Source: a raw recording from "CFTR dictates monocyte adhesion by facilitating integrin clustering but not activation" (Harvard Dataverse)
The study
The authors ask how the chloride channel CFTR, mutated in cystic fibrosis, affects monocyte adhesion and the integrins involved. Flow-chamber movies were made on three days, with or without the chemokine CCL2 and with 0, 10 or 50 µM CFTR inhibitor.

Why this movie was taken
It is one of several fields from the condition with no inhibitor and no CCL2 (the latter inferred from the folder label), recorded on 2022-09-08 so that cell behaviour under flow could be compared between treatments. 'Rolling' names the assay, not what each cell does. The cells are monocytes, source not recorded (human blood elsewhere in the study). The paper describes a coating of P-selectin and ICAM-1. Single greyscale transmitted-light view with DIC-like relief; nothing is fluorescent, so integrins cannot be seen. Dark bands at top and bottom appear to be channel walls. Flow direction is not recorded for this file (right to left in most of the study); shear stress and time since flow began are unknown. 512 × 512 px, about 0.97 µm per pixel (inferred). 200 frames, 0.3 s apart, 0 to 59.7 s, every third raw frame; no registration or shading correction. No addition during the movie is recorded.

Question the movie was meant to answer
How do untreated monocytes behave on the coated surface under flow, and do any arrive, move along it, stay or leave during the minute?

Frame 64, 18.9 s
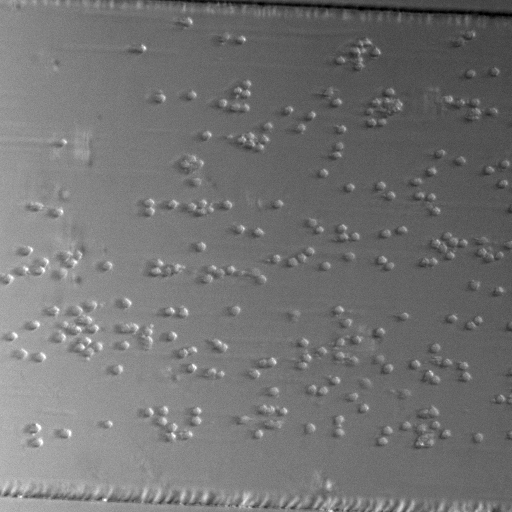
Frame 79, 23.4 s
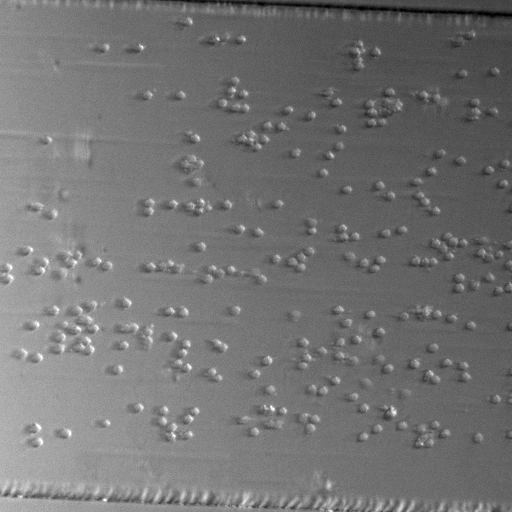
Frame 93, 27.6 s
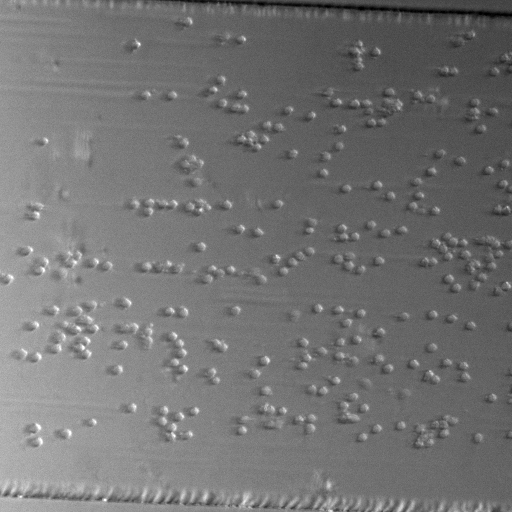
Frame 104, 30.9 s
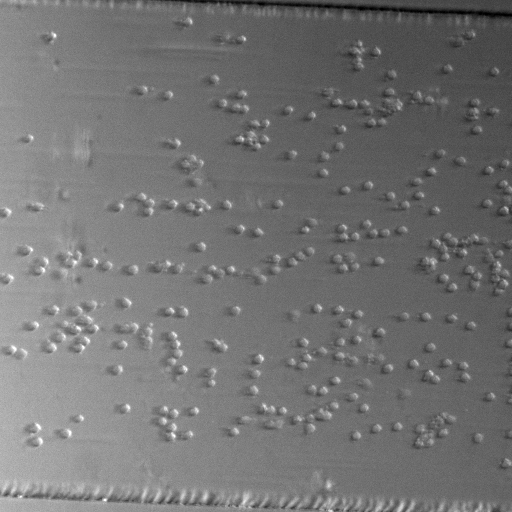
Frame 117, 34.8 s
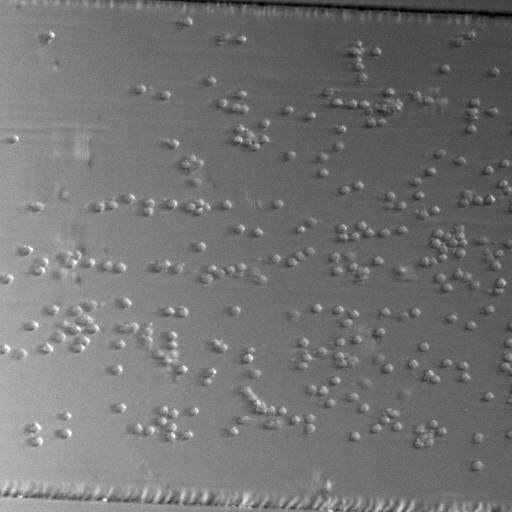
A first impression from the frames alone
Newcomers come to rest close to held cells, more often just downstream. What the frames show: repeated arrivals stop just beyond a held cell (22.8, 25.5, 26.1, 30.9, 59.4 s). The earlier tally was 46 of 54 lasting newcomers within about 25 µm of a held cell, 27 of them downstream and 14 upstream. Established knowledge: secondary tethering through L-selectin and PSGL-1 occurs in human monocytes. Inference: this may be the main route by which the surface fills without CCL2, and it would confound any treatment comparison based on cell counts, because early captures create later ones. Wakes of attached cells or sticky coating patches could give the same bias.

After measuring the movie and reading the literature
Monocytes land just downstream of cells already there
White blood cells arriving from the flow tend to be first seen on the surface just downstream of a cell that is already there (56 of 130 arrivals, against about 14 by chance), which fits the long-known 'secondary capture' effect and is not new.

First, what could not be tested: no molecule was blocked and no inert obstacles were filmed, so the cause of what follows is inferred.

Monocytes drifting over this P-selectin/ICAM-1 surface do not land at random. Detected cells rose from 203 to 319, and 130 landings lasting at least 3 s passed an image-difference check. Being within 25 um of another cell, the first reader's main number, means little: 125 qualified, crowding alone predicts about 110, and for near-stationary neighbours there is no excess (92 vs 91). The signal is at contact distance and has a direction. Within 15 um, 56 newcomers lay downstream of the nearest resident, 13 upstream and 28 beside, where chance gives about 14, 15 and 32. The strictest events split 17 to 2, and stringency or half of the field makes little difference.

Controls point to the resident cell rather than the place. The same landing points at other times had a cell just upstream less often (35 expected, 51 seen). The spot 12 px downstream of a stopping site received 9 landings while the site was occupied and 2 while it was empty, each landing counted once (ratio 5.6, CI 1.7-35). Pasted cells were found equally on both sides, so oblique shading is not the cause.

The directional excess recurs in four of five other fields, more weakly. The strict asymmetry is significant in one of them, and the same-site test is significant alone in one, null in field 2 (4 vs 7) and inconclusive in two, though pooled it holds (21 vs 18 in less exposure, ratio 2.3, CI 1.2-4.3). There the excess is clearer for rolling than stationary neighbours, and clumped arrival contributes in some fields.

Sampling every third frame matters: a cell that touched the upstream side and passed over within 0.3 s is recorded as landing downstream. Some events are tracking splits or could be a held cell displaced by an arrival.

The best explanation is collision-assisted secondary capture (about 0.75 that the resident cell promotes capture). L-selectin/PSGL-1 bonding and slowing by the obstacle cannot be separated. The excess is 32% of landings here and 9-15% in the other testable fields, so 'main route' is not supported. Many newcomers roll on rather than rest.

The record does not mention this; the paper could not be opened. Secondary capture of human monocytes is cited in PMC6527602, and downstream-side capture is described for tumour cells on neutrophils in PMC3281875. It is real but ordinary, a caution when counting cells.

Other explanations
1) Crowding alone: explains nearly all the 25-um figure (109.6 of 125), not contact excess or direction. About 0.03.
2) Sticky patches: against, same-site ratio 5.6 here and 2.3 in four others pooled; time-shift control 35 vs 51; landing spots not earlier occupied more than chance (0.03 vs 0.04). For: same-site test is null in field 2 at 12 px (4 vs 7) and inconclusive in two others. About 0.1.
3) Purely hydrodynamic obstacle effect, then ordinary P-selectin binding: not excluded; four other fields pooled show a raised rate at 24 px, 20 vs 11, ratio 3.5, CI 1.8-8.5. About 0.4; can act together with bonding.
4) Arrival in clumps: tumbling groups visible; burst landings 0.58 vs 0.55 permuted here, but 0.84 vs 0.77 in field 6 and 0.62 vs 0.55 in CCL2, so clumping contributes there; isolated landings still 24 vs 5 here.
5) Tracking breaks, passage over the resident within a frame, or an arrival pushing the held cell downstream: some breaks seen; strict filtering keeps 17 vs 2; exchange not excluded at 0.3 s. Perhaps a tenth of events or more.
6) DIC shading bias: excluded by pasted cells.

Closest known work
Nearest opened: PMC6527602 (passages), an L-selectin review stating that L-selectin/PSGL-1 in trans drives secondary tethering of human monocytes to already adherent leukocytes, citing Lim et al. 1998 J Immunol ('...PSGL-1-mediated secondary capture to human monocyte adhesion to P-selectin, E-selectin...under flow in vitro'). Same: monocytes, P-selectin, flow, cell-assisted capture. Differs: molecular evidence there; only positions here. The original was not found.
PMC3281875 (passages): moving tumour cells tend to be captured by an adherent neutrophil on its downstream side, not upstream or lateral, with reduced drag near contact. Same geometry, different cells, flow-based explanation.
PMC8230032 (passages): cites Walcheck et al. 1996 on neutrophil-neutrophil L-selectin/PSGL-1 interactions amplifying accumulation on P-selectin. Original not found.
Left as new: only the same-site with/without-cell quantification.

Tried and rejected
The 25-um tally as evidence: chance gives 84%. 'Main route': excess only 9-32% of landings. Upstream-half preference for the bias: both halves show it. Reuse of stopping places: not seen. Clumps as sole cause: not sufficient. Detector direction bias: rejected. Longer stay after assisted capture: 26.4 vs 23.6 s in main, no consistent difference. My earlier ratios 8.3 and 3.0 let one landing count at several sites; replaced by a check. The low upstream ratio (0.5) was not interpreted: cells landing upstream can roll into the site and so define it. Treatment differences not claimed: one field per treated condition.

